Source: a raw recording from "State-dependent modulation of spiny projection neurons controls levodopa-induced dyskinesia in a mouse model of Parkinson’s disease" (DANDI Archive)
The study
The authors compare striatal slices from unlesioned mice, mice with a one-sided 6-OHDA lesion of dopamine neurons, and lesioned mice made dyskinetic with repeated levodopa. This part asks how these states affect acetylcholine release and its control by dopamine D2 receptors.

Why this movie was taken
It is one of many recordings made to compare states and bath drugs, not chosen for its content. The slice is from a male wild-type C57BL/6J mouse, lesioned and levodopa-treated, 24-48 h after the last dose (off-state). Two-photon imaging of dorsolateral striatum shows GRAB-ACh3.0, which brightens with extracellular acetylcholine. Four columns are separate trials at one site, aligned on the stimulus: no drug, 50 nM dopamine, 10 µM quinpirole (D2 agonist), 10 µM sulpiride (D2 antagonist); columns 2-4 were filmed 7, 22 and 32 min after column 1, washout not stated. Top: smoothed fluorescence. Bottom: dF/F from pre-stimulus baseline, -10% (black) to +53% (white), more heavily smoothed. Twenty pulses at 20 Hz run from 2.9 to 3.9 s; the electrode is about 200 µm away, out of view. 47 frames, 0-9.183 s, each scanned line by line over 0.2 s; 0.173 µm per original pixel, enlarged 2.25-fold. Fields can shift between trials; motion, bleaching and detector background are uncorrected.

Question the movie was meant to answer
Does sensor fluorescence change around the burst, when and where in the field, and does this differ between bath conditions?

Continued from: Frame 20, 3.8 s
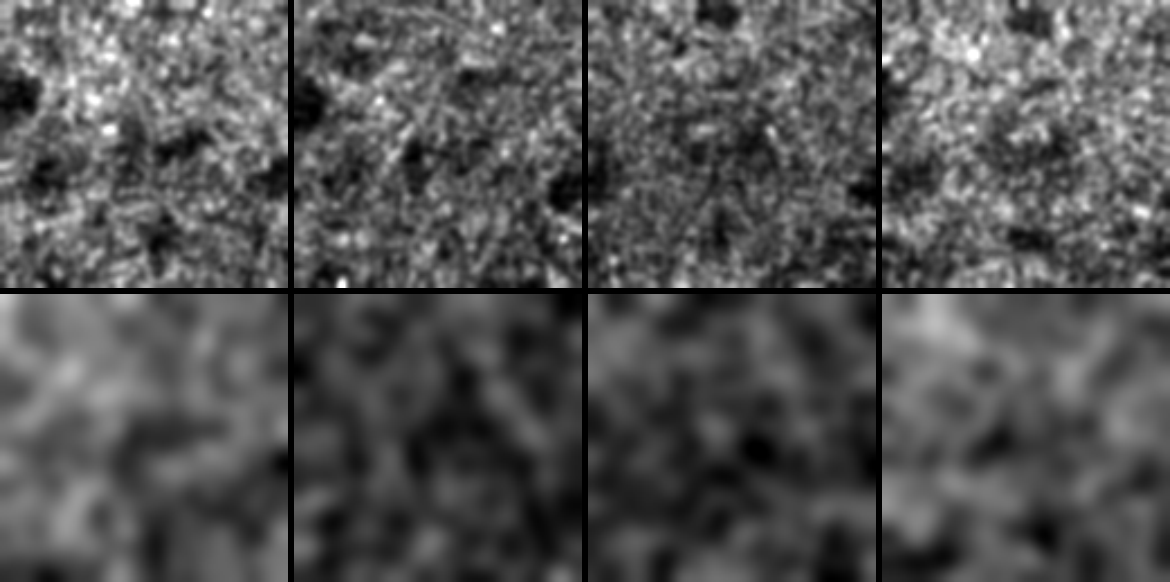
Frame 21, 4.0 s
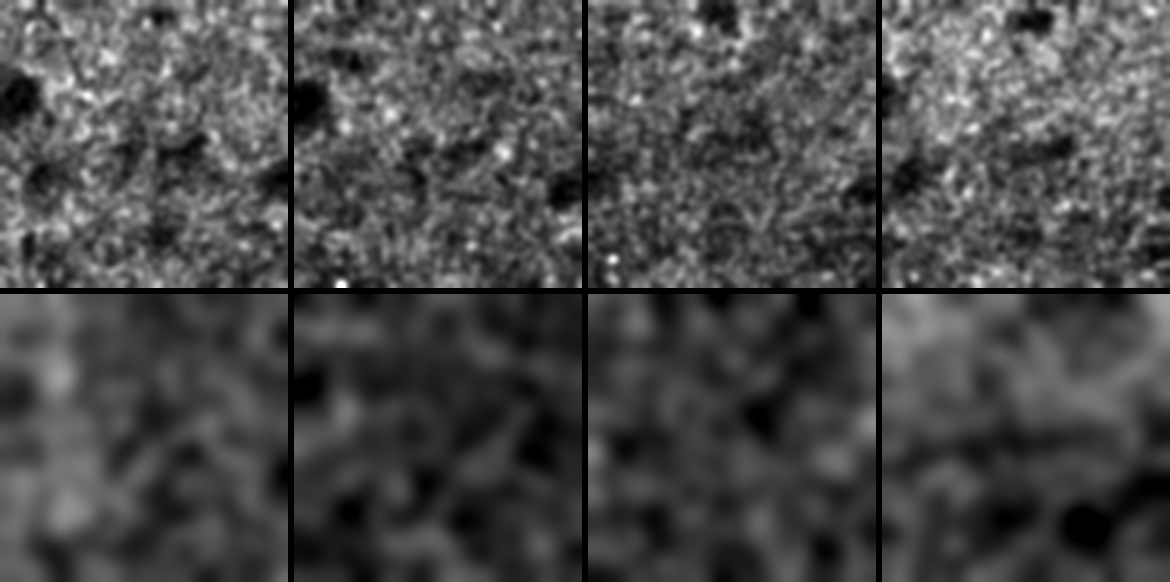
Acetylcholine clearance now runs without evoked release to oppose it: this is the first scan that falls wholly after the burst. The sensor dims across most of the neuropil without drug, from about 15 to 9 points. The clearest remnant lies along the side scanned first, at about twice the level of the other side, so much of that contrast is probably clearance continuing while the frame was read rather than a place that keeps its acetylcholine.

In sulpiride the decline is uneven in the other direction. The upper neuropil stays some 11 points above baseline, while the lower part dims sharply and falls below baseline in places. Scan timing cannot explain this, since each scan line crosses both parts. The upper neuropil was already higher at 3.6 and 3.8 s, and in the undrugged trial too, so slower loss there is possible, although the undrugged split has now closed. The dark band is new and cuts across scan lines without any movement of the unlabelled gaps, so noise probably exaggerates the contrast.

Dopamine and quinpirole change little, having little evoked signal left to lose. The lower sulpiride patch has now faded, weakening the case for a lasting release site there.

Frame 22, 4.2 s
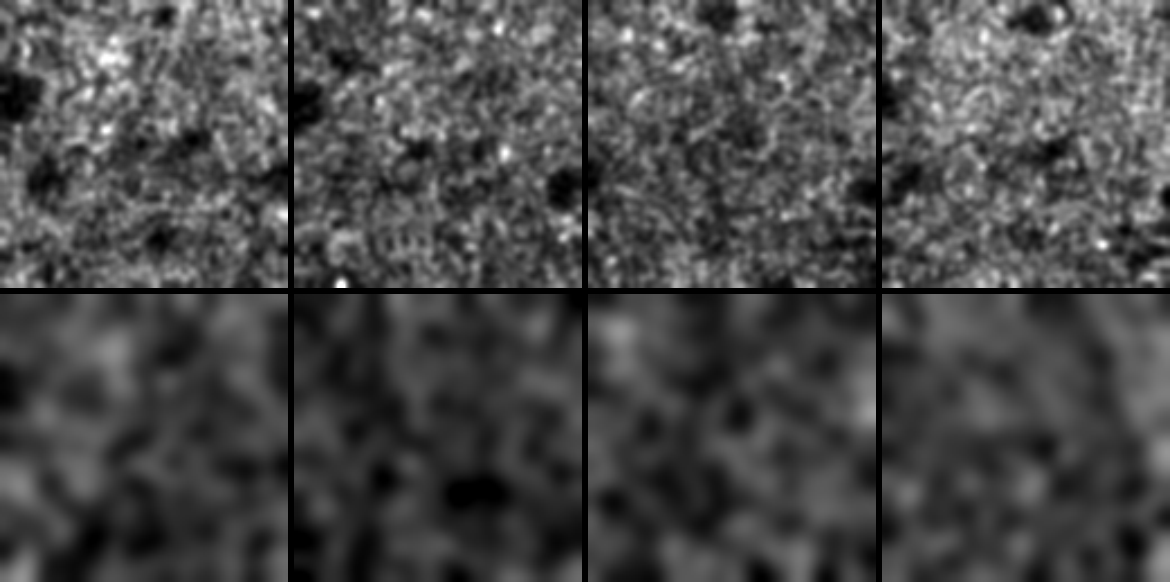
Acetylcholine clearance continues about 0.3 s after the last pulse, and the conditions are converging. In sulpiride the upper neuropil dims while the lower neuropil, which had dropped below baseline in places, recovers to modestly above it. Acetylcholine would hardly rebound there without stimulation, so noise probably exaggerated the split at 4.0 s, but the upper part still reads a little higher, as it has since late in the burst.

Without drug, the sensor dims a little further and the remnant along the first-scanned side breaks into weaker patches. In another dyskinetic slice given a single pulse, less than a fifth of the signal remained by this delay; here about two fifths of the 3.8 s level remains without drug and more in sulpiride. Slow unbinding from the sensor is therefore unlikely to be the whole of this tail, and some continuing release or slower clearance after the burst may add to it. Sulpiride stays only slightly above the undrugged trial, which gives little sign that D2 block prolongs the signal.

Dopamine lies close to baseline. Quinpirole changes little overall and now nearly matches the undrugged trial, so the D2 agonist effect shows in the size of the evoked rise rather than in this tail. A brighter quinpirole patch at one edge was already present at 4.0 s, but it remains within the range of earlier flicker.

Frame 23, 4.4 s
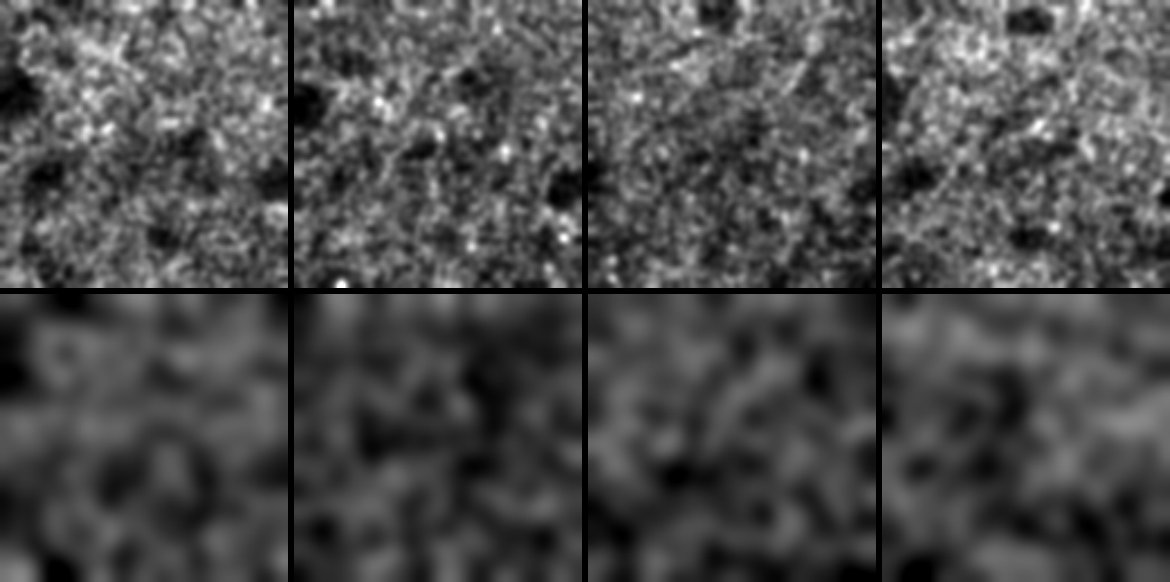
Acetylcholine decline has stalled about half a second after the last pulse: no condition falls further, and the undrugged and dopamine trials edge up within or near noise. Without drug, the sensor stays about 7 points above its pre-burst level and is spread more evenly across the neuropil. Sensor merely releasing old ligand should keep dimming, and after a single pulse in another dyskinetic slice the signal was nearly gone by this delay. Low-level continued release, perhaps from interneurons firing after the burst, is therefore a fair alternative to slow unbinding.

In sulpiride, the upper neuropil and one side stay raised while darker spots appear in the middle. These spots were not there 0.2 s ago and the unlabelled gaps have not moved, so noise explains them better than local clearance; the raised upper part has lasted for several frames. Sulpiride's overall level is still close to the undrugged one, again giving no sign of a longer signal under D2 block.

Dopamine is lowest but still about 4 points above its pre-burst level. The quinpirole edge patch has gone, confirming it as flicker, and quinpirole again sits slightly below the undrugged trial, so their near-match at 4.2 s was not firm.

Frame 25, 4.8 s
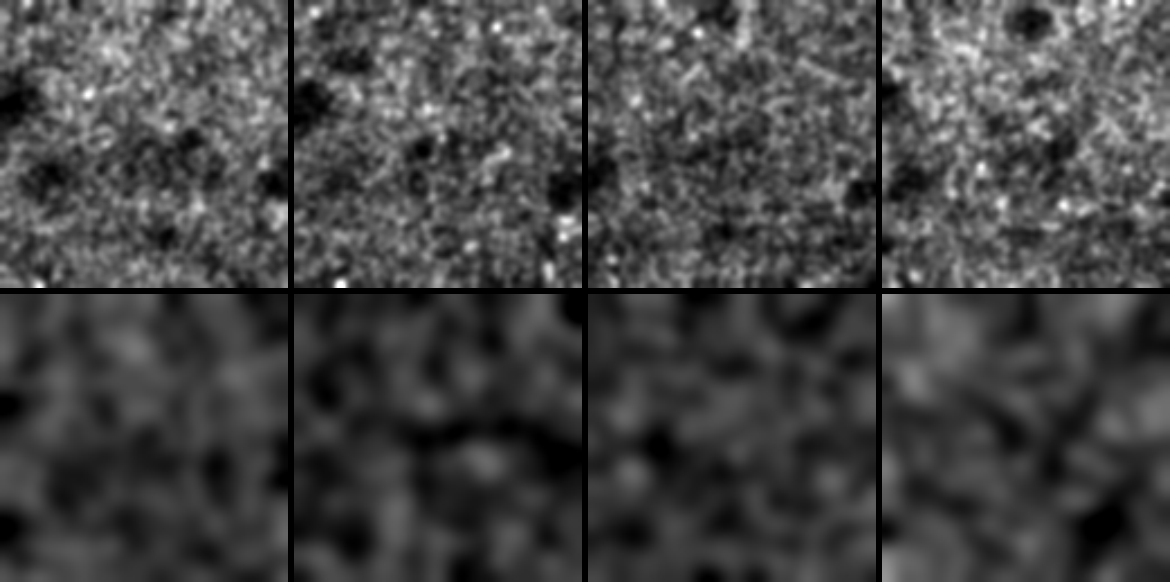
Acetylcholine without drug is settling back toward rest: nearly a second after the last pulse, the sensor has dimmed across most of the neuropil, most of it since 4.6 s, and sits only slightly above baseline. This field-wide loss fits the end of whatever slow release or clearance followed the burst, although noise could exaggerate the size of a single-frame step.

Sulpiride dims as well and stays close to the undrugged trial. The two were equal at 4.6 s and differ by only about 1.5 points now, no more than at 4.2 s and about as much as frames flicker, so D2 block still gives no clear sign of a longer signal. Its upper neuropil kept more signal than the lower at 4.6 s, but that contrast is shrinking. The mid-field dark spots I noted there at 4.4 s had largely gone by 4.6 s, as expected of noise.

Dopamine and quinpirole are within a few points of baseline. Dopamine's new dark band, which cuts across the scan lines, was absent one frame earlier and is unlikely to be a local drop in acetylcholine.

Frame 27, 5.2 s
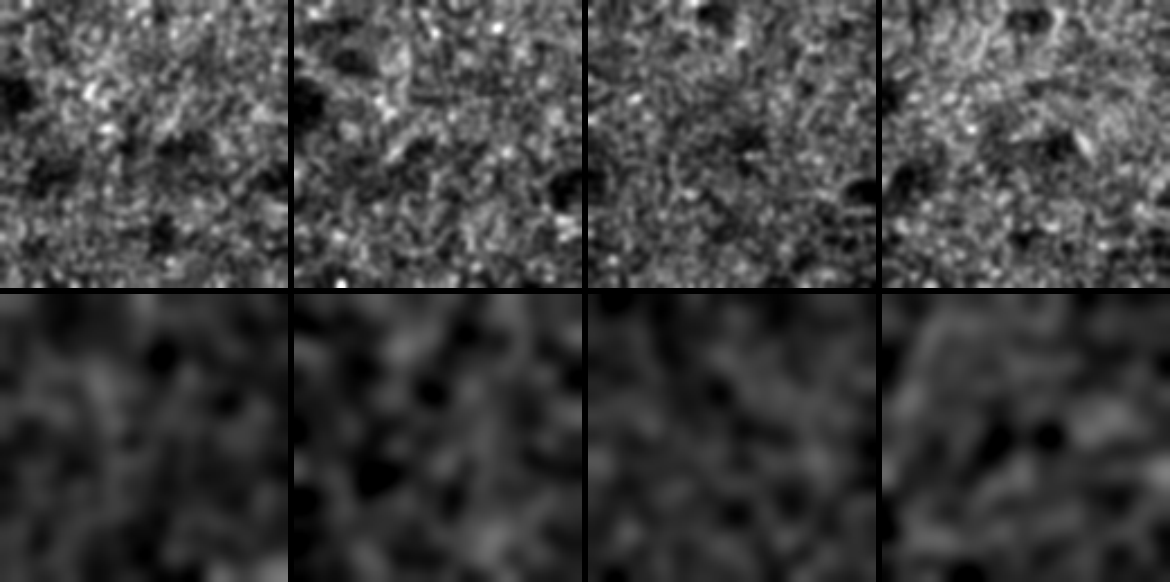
Acetylcholine in both the undrugged and sulpiride slices is now settling to rest, about 1.3 s after the last pulse. The sensor dims across most of the neuropil in both, by about 4 points without drug and 2-3 in sulpiride since 4.8 s, and the raised upper region in sulpiride does not last. The undrugged trial is now within a point of its pre-burst level and sulpiride stays 2-3 points above it. That is the widest gap of the tail but rests on one frame, so a slower tail under D2 block has little support. Acetylcholinesterase has probably long since cleared the transmitter released by the burst.

Sulpiride's mid-field dark spots lie around an unlabelled gap, with a brighter patch on one side. The gap has not moved by more than about 0.1 µm, so noise, or at most a slight focus change, explains them better than local acetylcholine changes.

Dopamine and quinpirole are close to baseline too, and dopamine's dark band had gone by 5.0 s, as expected of noise.

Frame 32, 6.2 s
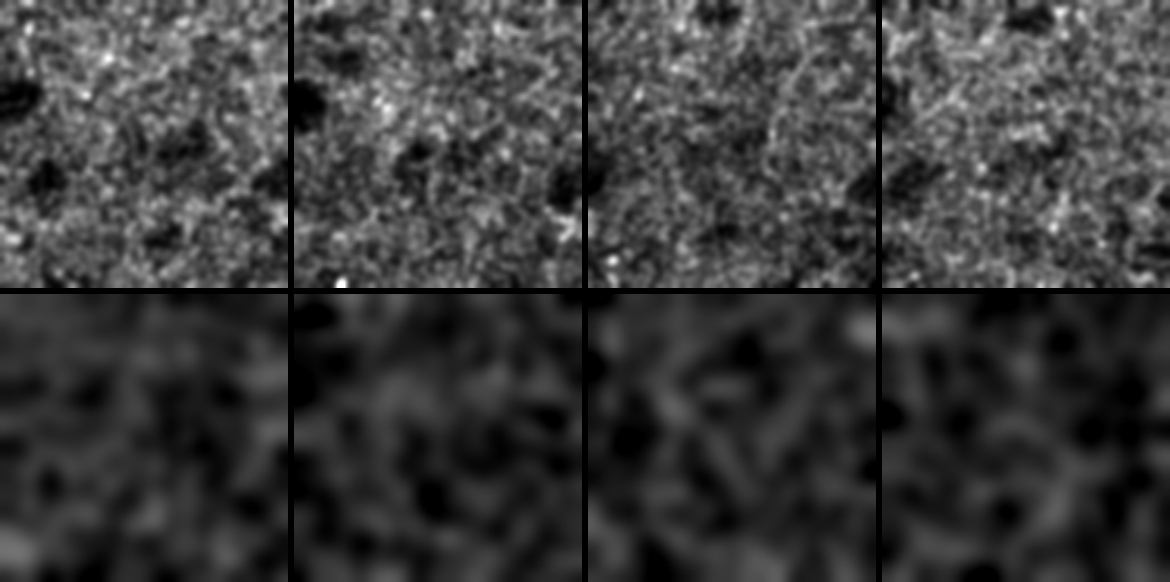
Acetylcholine in all four conditions is now close to its pre-burst level, more than 2 s after the last pulse. The small sulpiride excess seen at 5.2 s is gone by 5.4 s, when its neuropil no longer stands above the undrugged trial, so that gap was probably flicker. Both then drift down by a few points at most, and bleaching could contribute.

No trial settles into a sustained dip below its pre-burst level. Cholinergic interneurons in healthy slices can pause after strong input, partly through D2 receptors, but in dyskinetic mice off levodopa that pause is lost and quinpirole does not restore it (PMC12187130). The missing dip fits that finding, although a short pause could be hidden by other axons' release and noise, so its absence here is not firm.

Sulpiride's paired dark spots vanished within 0.2 s, and one near the same unlabelled gap returned briefly at 5.8 s, as noise beside a dim gap would do. At 6.2 s a small edge patch is brightest in quinpirole, with only a fainter one at the edge of the sulpiride field; neither built up beforehand enough to suggest spontaneous release.

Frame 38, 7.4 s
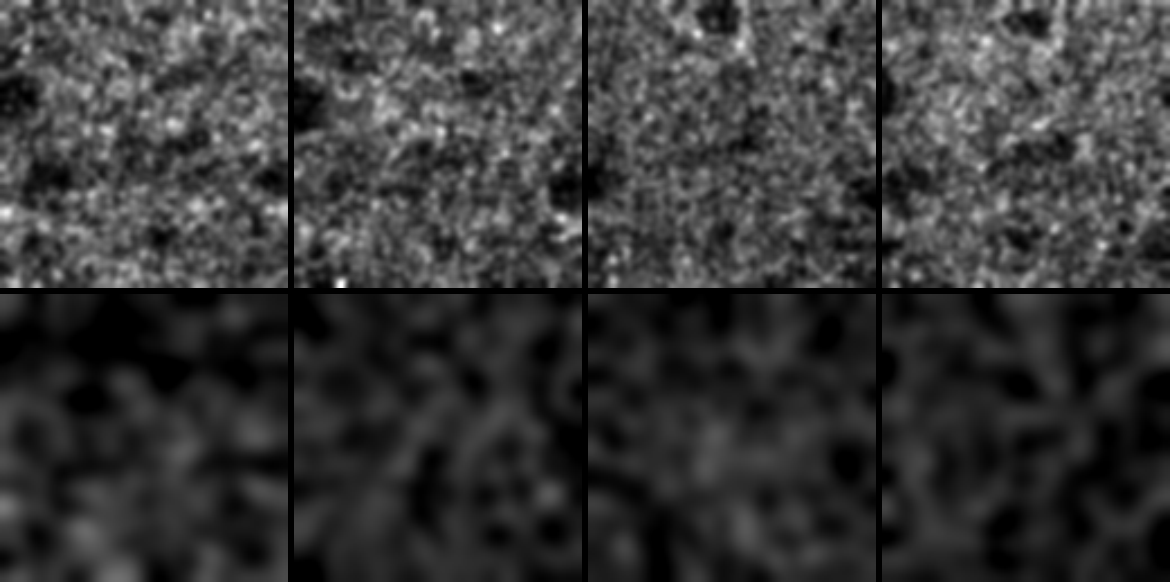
Cholinergic axons show no further coordinated release, and acetylcholine stays near its pre-burst level in all four conditions about 3.5 s after the last pulse. The edge patches at 6.2 s do not persist, and a small bright spot in sulpiride at 7.2 s is gone 0.2 s later. A third or so of a real puff should still be visible after one frame, so D2 block again reveals no convincing spontaneous event.

Without drug, the upper neuropil now falls below baseline while the lower part stays slightly above it. A weaker split of the same sense was already there at 7.2 s. A pause in interneuron firing should lower acetylcholine more gradually and across the whole 22 µm field, and the unlabelled gaps have not moved, so noise on a slow local drift is likelier. Sulpiride's darker upper areas at 7.0 and 7.2 s shift and shrink as noise would.

Sulpiride and the undrugged trial sit 1-2 points lower than at 6.2 s, but uncorrected bleaching could explain that without reduced tonic release.

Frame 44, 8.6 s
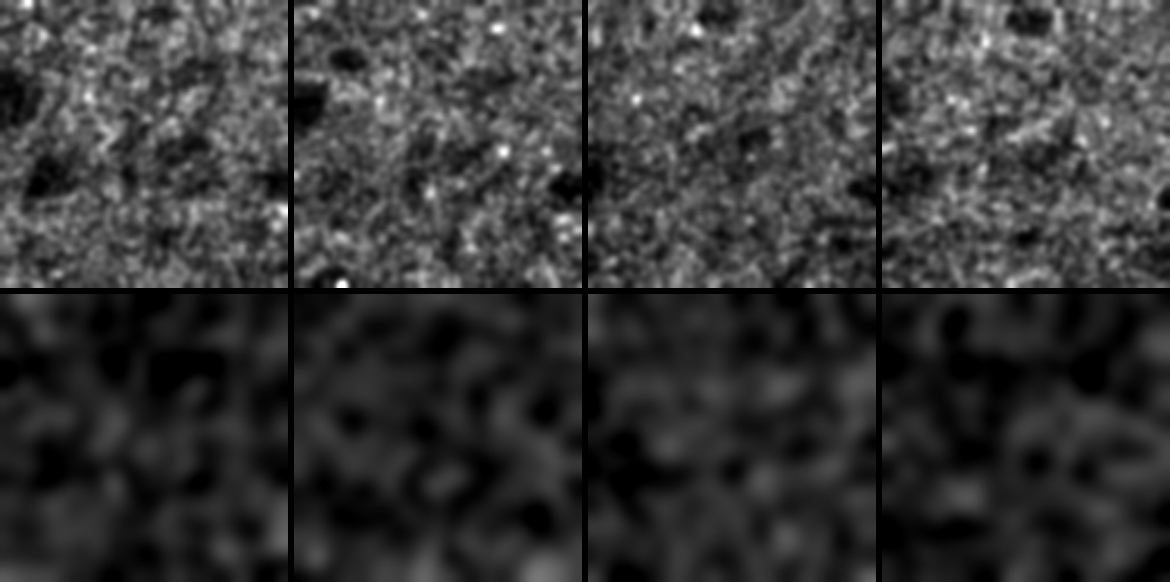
Acetylcholine remains near its pre-burst level in all four conditions, up to about 4.7 s after the last pulse, with no second coordinated release. Without drug, much of the field reads modestly high at 7.6 s and falls back at 7.8 s. A rise shared across the neuropil is what spontaneous interneuron firing might produce, but GRAB-ACh3.0 should still hold about a third of it one frame later, and instead the field drops below its earlier level, so noise or a brief focus change is likelier. The upper neuropil, low at 7.4 s, joins this one-frame rise and then returns to 3-4 points below baseline, where it largely stays. A low level lasting more than a second is not a brief pause in firing; slow bleaching or local drift fits it better.

In sulpiride, a dark area along one side at 7.6 s and a brighter upper patch at 7.8 s each fade within a frame or so, so D2 block still unmasks no convincing spontaneous event. Sulpiride and the undrugged trial both end about 3 points low, against 1-2 in the agonist trials. Tonic acetylcholine may continue, but normalised traces cannot show its level.

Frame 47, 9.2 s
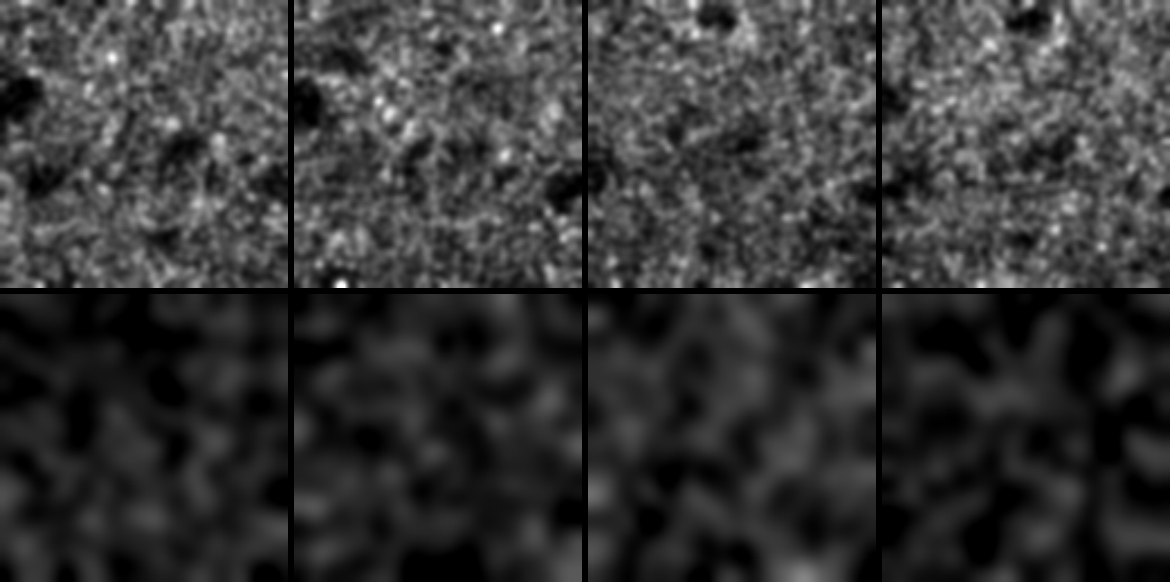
Cholinergic axons end the recording without a second coordinated release, and acetylcholine stays near its pre-burst level in all four conditions, about 5 s after the last pulse. In quinpirole, neuropil along one side reads modestly high at 9.2 s, but the pattern was patchier 0.2 s earlier, so this is no buildup. Without drug, a mild rise in the lower neuropil at 9.0 s has mostly gone by 9.2 s. Sulpiride and the undrugged trial have slid by about 0.7-0.8 points per second since 6 s, the agonist trials by 0.2 or less. Bleaching is the simplest cause but should act much alike in every trial, so focus drift or slightly lower tonic release after the larger responses cannot be excluded.

Over the whole movie, the axons responded within the first pulse or two, peaked early and began to fade before the burst ended. Dopamine made that response smaller, and quinpirole also nearly abolished its first 0.1 s, so D2 receptors probably can still restrain release in this dyskinetic, off-state slice. Sulpiride's early excess only hints at residual restraint. One sequential trial per drug cannot exclude drift, or show how lesion or levodopa altered this control.

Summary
Striatal cholinergic axons release acetylcholine, acetylcholinesterase removes it, and D2 receptors can restrain its release. From 0 to 2.8 s GRAB-ACh3.0 in the neuropil dimmed by 5-8 points in every trial over the first second or so, probably bleaching, and then showed only shifting flicker, with no convincing spontaneous event in any condition. In the 3.0 s frame acetylcholine rose across most of the neuropil. Because the scan sweeps the field in 0.2 s, it shows that the rise took about 50 ms, so the first pulse or two gave most of the response: about 24 points without drug, 32 in sulpiride and 11 in dopamine. Quinpirole stayed near baseline for about 0.1 s longer and reached 13 points only at 3.2 s. Sulpiride was already slipping at 3.4 s, and from 3.6 s every trial faded with pulses still arriving, so release per pulse was probably falling behind clearance. After the last pulse the conditions converged, the decline stalled at 4.2-4.4 s, and all were near their pre-burst level by 5.2-5.4 s. No second coordinated release followed through 9.2 s. The tail outlasts the sensor's own decay after a single pulse in another dyskinetic slice, so some continued release or slower clearance may contribute.

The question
The movie answers this partly. Sensor fluorescence changes around the burst in all four trials: it rises at 3.0 s, or 3.0-3.2 s in quinpirole, fades from 3.4-3.6 s and is mostly gone by 4.8-5.2 s. The rise spreads across most of the 22 µm field. The dark edge in the 3.0 s frame is scan timing, but other unevenness is shared by the undrugged and sulpiride trials and probably reflects fixed local differences in release or sensor; late in the burst the upper neuropil also fades less in both. Conditions differ most at 3.0-3.8 s: dopamine and quinpirole reach only about half the undrugged peak, and quinpirole is far weaker than dopamine at first. Sulpiride exceeds the undrugged trial only at 3.0-3.2 s, and they match from 3.4 s. One sequential trial per drug leaves drift possible, and the effects of lesion and levodopa cannot be judged from this movie alone.

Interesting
1. Acetylcholine began falling before the burst ended, and small responses under D2 agonists faded in proportion at least as fast as large ones. Simple vesicle exhaustion by the amount released fits that poorly; a shared cause, such as failing axon excitation or changed clearance, may matter more. Muscarinic autoinhibition is possible, but M4 autoreceptors on these neurons are reduced after dopamine lesion (PMC11578179). I am confident of the fade, not of its cause. Varying pulse number, and repeating the burst with a muscarinic M2/M4 antagonist, chosen or controlled for because the sensor is itself muscarinic-based, would help.

2. Dopamine at 50 nM and 10 µM quinpirole limited the later response about equally, but quinpirole almost abolished the first 0.1 s and release then built up, as expected of a low initial release probability. Confidence is moderate: there is one trial each and carry-over is possible, but two other dyskinetic slices show the same order at onset. Dose-response curves in randomised order, with sulpiride added to dopamine, in all three mouse groups, would test it.

3. Sulpiride's excess was early and gone by 3.4 s. In two recordings from unlesioned mice it did the reverse, changing the first response little but slowing the fade, as if evoked dopamine normally cuts release short through D2 receptors. Losing that late effect here would fit the dopamine lesion, but confidence is low with so few slices. Faster imaging of short trains in all three groups, with repeats and D2 deletion from cholinergic neurons, would test it.

